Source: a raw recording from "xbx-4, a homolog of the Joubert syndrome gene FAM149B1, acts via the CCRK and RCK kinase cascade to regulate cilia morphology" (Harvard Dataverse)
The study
XBX-4 is the C. elegans homolog of the Joubert syndrome protein FAM149B1. The authors filmed GFP-tagged XBX-4 in sensory cilia of live worms, wild type or mutant for dyf-18, which encodes the worm's CCRK kinase. Recordings cover amphid and AWA cilia in the head and phasmid cilia in the tail.

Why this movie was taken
It is one of many raw recordings collected to make kymographs and measure particle velocities. All deposited recordings are included, also those filed as not moving or discarded, so movement should not be assumed; which group this one belongs to is not stated here. It shows the tail of a dyf-18 mutant at the phasmid cilia. Grey is GFP::XBX-4, expressed from the xbx-4 promoter (promoter and tag order inferred from the file name); dendrites and tissue autofluorescence may also appear. Single plane, one channel (488 nm), 343 frames 0.301 s apart, 0 to 102.9 s; 512 x 512 px, 0.133 µm per pixel (field about 68 µm). No stimulus is recorded; age, immobilisation and orientation are unknown. Light smoothing, fixed contrast with gamma 0.5 (brightest spots may clip), no bleach, drift or focus correction.

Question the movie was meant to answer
How is GFP::XBX-4 distributed in phasmid cilia of a dyf-18 mutant, and does any of it move along them, in which direction and how fast?

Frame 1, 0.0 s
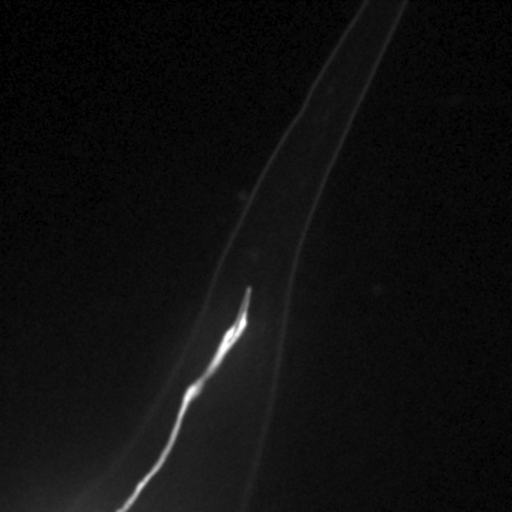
The movie looks into the tail at phasmid sensory neurons, probably PHA and PHB of one side. Each sends a dendrite backward to end in a cilium within a channel made by sheath and socket glia. In normal cilia, kinesin-II and OSM-3 carry intraflagellar transport (IFT) trains toward the tip, and dynein-2 returns them, at roughly 0.5 to 1.5 µm/s. DYF-18/CCRK is thought to act with the kinase DYF-5 to restrain cilium length and control motor and cargo handling near the tip. The experiment asks where XBX-4 sits without DYF-18, and whether it still travels.

At the start, GFP::XBX-4 fills the dendrite as well as the ciliary region, so it is not confined to cilia. It is concentrated in a swelling where the dendrite bends and in two bright, side-by-side dilations about 9 to 12 µm farther on, with a dimmer, thin process extending about 5 µm beyond. The paired dilations suggest two neurons lying together. With no base marker, the first swelling could be the ciliary base, making the cilia unusually long and bulged, or a dendritic varicosity, with the bases at the dilations. The strongest spots may be clipped, and one frame cannot reveal transport.

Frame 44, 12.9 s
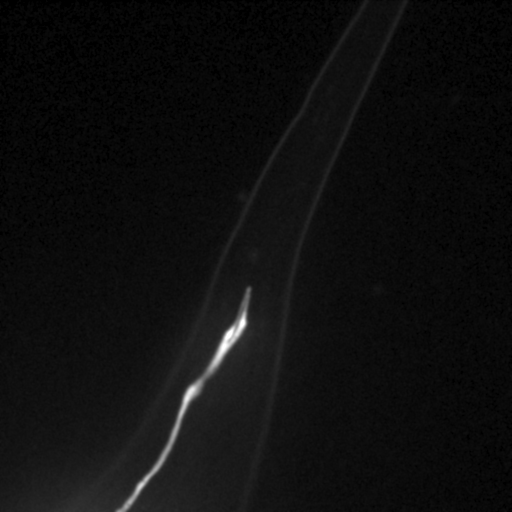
The phasmid endings hold their overall GFP::XBX-4 pattern for these 13 s while a small amount of the protein appears to move toward the tip. The swelling at the bend, the paired dilations and the thin process beyond them keep their positions, and the process ends at the same point, so there is no net growth or shortening. All parts dim by roughly 5 to 15%, probably through bleaching. The tail is almost motionless, so this motion is not the worm's.

From about 5 s a faint patch can be followed in the fine strand that leaves the proximal dilation. It creeps at first, about 0.1 µm/s, then moves at about 0.3 µm/s into the thin process, covering a little over 1 µm by 13 s. Base-to-tip travel that begins slowly is what an IFT cargo would show: in wild-type phasmid cilia, single kinesin-II motors speed up from about 0.1 to 0.35 µm/s across the transition zone and go faster beyond it (PMC11043347). The patch is only several per cent brighter than its surroundings, so I hold this one moderately. The bright dilations could hide similar patches.

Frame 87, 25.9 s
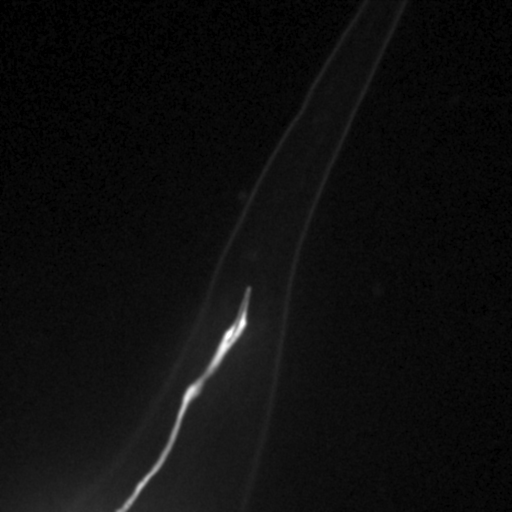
The phasmid endings still hold their large GFP::XBX-4 pools in place from 13 to 26 s, and the process ends at the same point, but the dim process shows traffic. The patch that entered it keeps going at about 0.3 µm/s and comes within about 1 µm of the tip near 16 s. Between about 18 and 23 s a fainter patch seems to move the other way, from the process back toward the proximal dilation, at about 0.4 µm/s. That would be retrograde transport, probably by dynein-2, although the speed is low for it and this is a single weak event.

An outward patch followed by an inward one fits protein being exchanged between base and tip and not merely parked there, but nothing shows that the same molecules turned round. If import were outpacing retrieval strongly, the tip might be expected to fill, and it does not visibly do so. The large pools are therefore probably retained locally or balanced by exchange. If loss of DYF-18 caused the bulges, they probably built up much more slowly and are seen here as an established state; this movie alone cannot assign them to the mutation.

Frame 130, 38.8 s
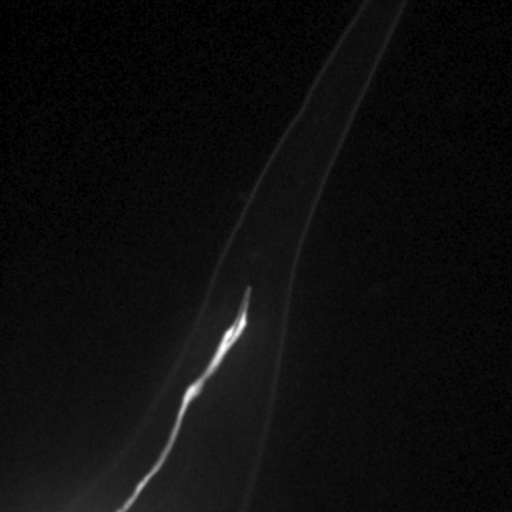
The phasmid endings change brightness abruptly at about 26.3 s, almost certainly because the neuron shifts in depth and not because XBX-4 moves. Within two frames, about half a second, the dendrite and thin process lose about a fifth of their signal, while the stretch between the swelling and the dilations gains about 20 to 40%, with no sideways shift. No motor or diffusing protein could redistribute along some 30 µm that fast, and a slanted neuron crossing a single focal plane would look exactly like this. Brightness cannot be compared across that moment, even between compartments.

The tip-directed traffic is clearer after the shift. One patch travels about 2 µm along the strand and process between about 28 and 36 s at roughly 0.27 µm/s. A brighter one leaves the proximal dilation at about 34 s and creeps at little more than 0.1 µm/s, as expected of a train near the transition zone, where kinesin-II is slow (PMC11043347). The pools remain in place, which needs its own explanation: the dilations may simply be thicker and contain more cytoplasm, or XBX-4 may be bound there. A volume marker would help separate these, and photobleaching recovery would test exchange.

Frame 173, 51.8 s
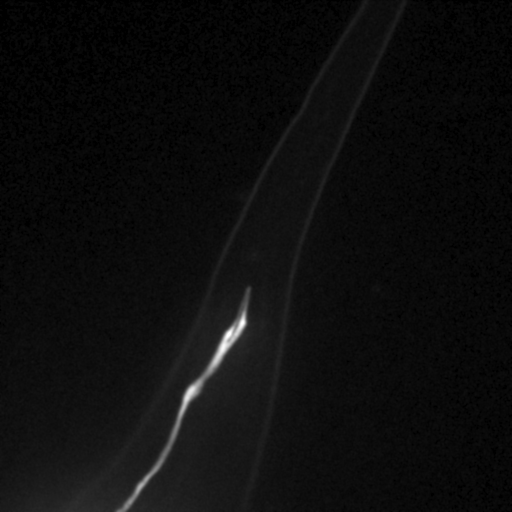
The phasmid ending delivers the clearest packet of GFP::XBX-4 so far toward the tip. The patch that left the proximal dilation lingers in the fine strand until about 41 s, then speeds up to about 0.4 µm/s and nears the end of the process at about 50 s. Its whole run is close to 4 µm in 17 s. Accelerating away from the base is the usual behaviour of anterograde IFT in these neurons, where slow kinesin-II gives way to faster OSM-3 (PMC11043347), although the movie does not show which motor carries it. The pools dim gradually and stay in place.

The two dilations are slightly staggered, as if each neuron had its own enlargement at a slightly different level. That would fit the base compartments of PHA and PHB, where cargo waits to enter the cilium, and a slow start immediately beyond the proximal dilation supports a cilium beginning there. Bulges within two abnormal cilia are now less likely. The process looks dim, but a cilium only about a quarter of a micrometre wide holds little volume, so dimness alone does not mean XBX-4 is poorly admitted. A base marker would settle it.

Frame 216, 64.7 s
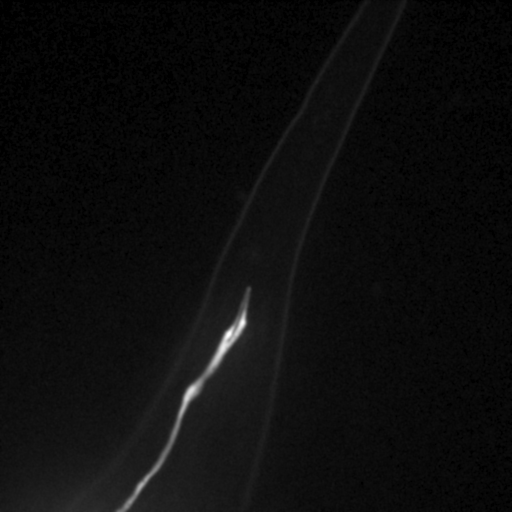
The phasmid endings keep GFP::XBX-4 in the same arrangement to 65 s, and traffic in the process is faint in this interval. A weak streak creeps outward at about 0.13 µm/s from about 54 s but is hard to separate from noise, and near 62 s another patch begins to leave the proximal dilation. Dendrite, swelling and dilations keep dimming, the dilations by about 5 to 10% since 52 s. That is a steady decline and not flicker, most simply bleaching with some continued change of depth, so it is not evidence of export.

Length offers a second clue to where the cilia begin. Wild-type phasmid cilia are about 8 µm long (PMC11043347). Measured from the dilations, the visible ending is about 5 to 7 µm, near normal; measured from the swelling at the bend, it would be about 16 µm, roughly double. The first fits bases at the dilations, as the starting point of the traffic does. Loss of this kinase is known to lengthen cilia (PMC9391949), so overlong cilia are not excluded by length alone, and a dim tip could extend unseen.

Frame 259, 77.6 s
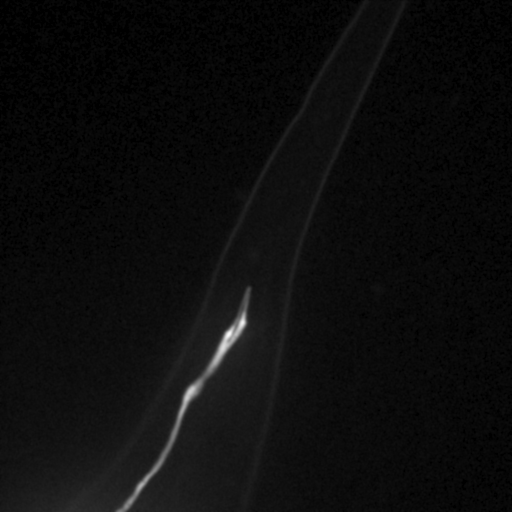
The phasmid ending carries another patch of GFP::XBX-4 along its whole visible process. It leaves the proximal dilation slowly, at under 0.2 µm/s, gains speed to about 0.3 µm/s, and reaches the distal part of the process by about 77 s. Near 70 s a second patch starts behind it at about 0.1 µm/s. Successive departures with the same slow start point to repeated loading at one place, as expected where IFT trains assemble at a ciliary base. The pools and the endpoint stay put, so what leaves in a patch must be small compared with what remains.

The arrangement just beyond the dilations fits this. The fine strand that carries the patches runs from the more proximal dilation alongside the distal one, and the two signals converge into the single thin process. This would fit PHA and PHB each sending a cilium into the shared glial channel, where two closely packed cilia are too near to resolve. It favours bases at the dilations. Traffic in the shared process could therefore come from either neuron, and one cilium ending short would be hard to recognise.

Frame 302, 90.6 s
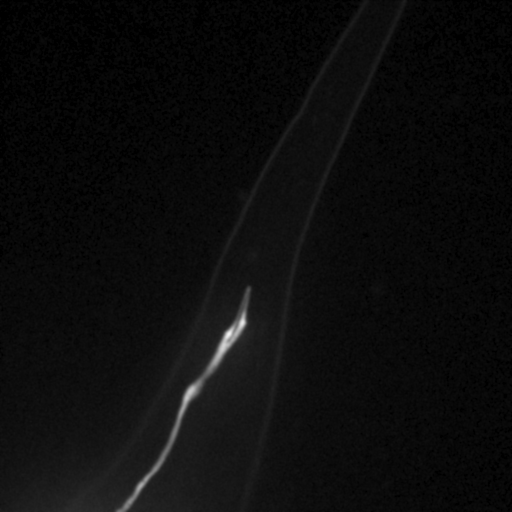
The phasmid ending continues to send GFP::XBX-4 outward, slowly. The patch that started near 70 s creeps along the fine strand at about 0.1 µm/s, then quickens to nearly 0.2 µm/s as it enters the process, reaching its middle by about 90 s. No equally clear return is visible, so retrieval may be carried by patches too faint or too diffuse to follow. The process neither extends nor retracts, so any length defect is an established state, and the delivered XBX-4 is not accompanied by visible growth.

Where the process ends raises a further question. Phasmid cilia normally reach the outside through a pore on the side of the tail, and dyf genes are named for mutants whose neurons fail to take up dye from outside. The visible process ends about midway between the two edges of the tail. In a side view the pore could lie there, facing the viewer, but a cilium stopping short inside its glial channel could look the same. Dye uptake or a socket marker would distinguish these; XBX-4 could also simply fade before the true tip.

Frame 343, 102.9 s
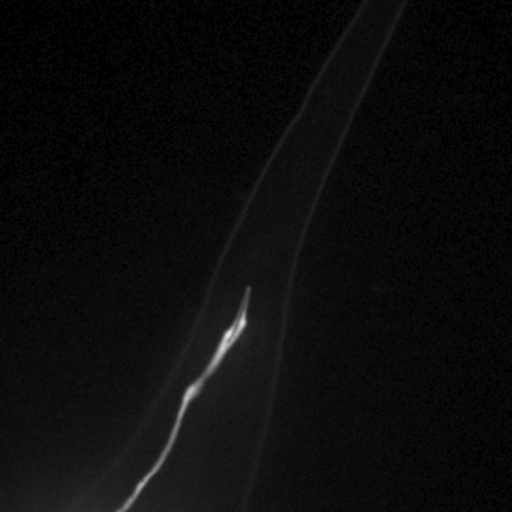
The phasmid endings finish the recording with GFP::XBX-4 arranged as it was at the start: the swelling at the bend, the staggered dilations and the thin process are all in place, and the process ends within about 0.2 µm of its first position. One outward patch passes the middle of the process by about 93 s, and a weaker one creeps from the proximal dilation at about 0.1 µm/s. Every compartment is now about 40 to 50% dimmer than at 0 s. Similar losses throughout fit bleaching better than export from any one place.

For this dyf-18 mutant, XBX-4 therefore still reaches the ciliary region, enters the cilium beyond the proximal dilation, and moves along it toward the tip in occasional packets, with no net redistribution over 103 s. Association with IFT trains is the likely reason, because direction, starting place and acceleration all match, but no IFT component is labelled here. Most visible XBX-4 does not move in packets, and weak or closely spaced trains could pass unnoticed. Effects of losing DYF-18 need matched wild-type recordings.

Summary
PHA and PHB sense chemicals through cilia at the ends of dendrites in the tail, probably the neurons shown here. IFT, known from other work, builds and maintains such cilia, and DYF-18/CCRK helps restrict their length (PMC9391949). In this dyf-18 mutant, GFP::XBX-4 already fills the dendrite at 0.0 s, with larger pools in a swelling at the bend and two staggered dilations, and a dimmer process about 5 µm long beyond them. That arrangement persists to 102.9 s, and the process neither extends nor retracts. Within it, small patches of XBX-4 leave the proximal dilation along a fine strand and move toward the tip, most clearly at about 34 to 50, 62 to 78 and 70 to 93 s. They start at about 0.1 to 0.2 µm/s and speed up farther out. At about 26.3 s the dendrite and process dim abruptly while the stretch before the dilations brightens, which is almost certainly a shift in depth. Over the whole recording every compartment loses about 40 to 50%, most simply bleaching. The ciliary base probably lies at the dilations, where the traffic starts, but no marker confirms it.

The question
The movie answers much of it. Distribution is clear throughout: GFP::XBX-4 occupies the dendrite, the swelling, the paired dilations and the thin process. Some of it moves. Three clear patches and two or three fainter ones travel base to tip, at about 0.1 to 0.2 µm/s near the proximal dilation and about 0.2 to 0.4 µm/s farther out. One weak patch, at about 18 to 23 s, seems to return at about 0.4 µm/s, so retrograde movement is only suggested. Strong trains at 0.7 to 1 µm/s are not seen; patches a fifth as bright as the process should have been noticed, fainter ones might not. The slow start resembles single kinesin-II motors crossing the transition zone of wild-type phasmid cilia (PMC11043347). Whether DYF-18 loss changes speed or frequency is not answered: one wild-type recording shows similar slow outward streaks, and several recordings per genotype would be needed.

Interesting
1. XBX-4 packets creep out of the proximal dilation and then accelerate. I am fairly confident of the direction and less so of exact speeds. Simultaneous imaging of an IFT-B protein or kinesin-II would show whether they are IFT trains.

2. The two dilations are staggered and seem to feed one thin process. Traffic starting at the proximal one favours two neurons with bases at different levels and closely packed cilia over bulges in abnormal cilia. Two wild-type recordings also show a process of about 6 to 8 µm beyond a dilation. A transition-zone marker such as MKS-5, with PHA and PHB labelled separately, would test it. The swelling 9 to 12 µm earlier is then more likely a dendritic varicosity.

3. The sudden brightness change at 26.3 s could be mistaken for redistribution, yet it happens along the whole ending within about half a second. I am confident it is not transport. A volume marker in a second channel would separate depth changes from real gains and losses, and photobleaching recovery would separate retention in the dilations from simple thickness.

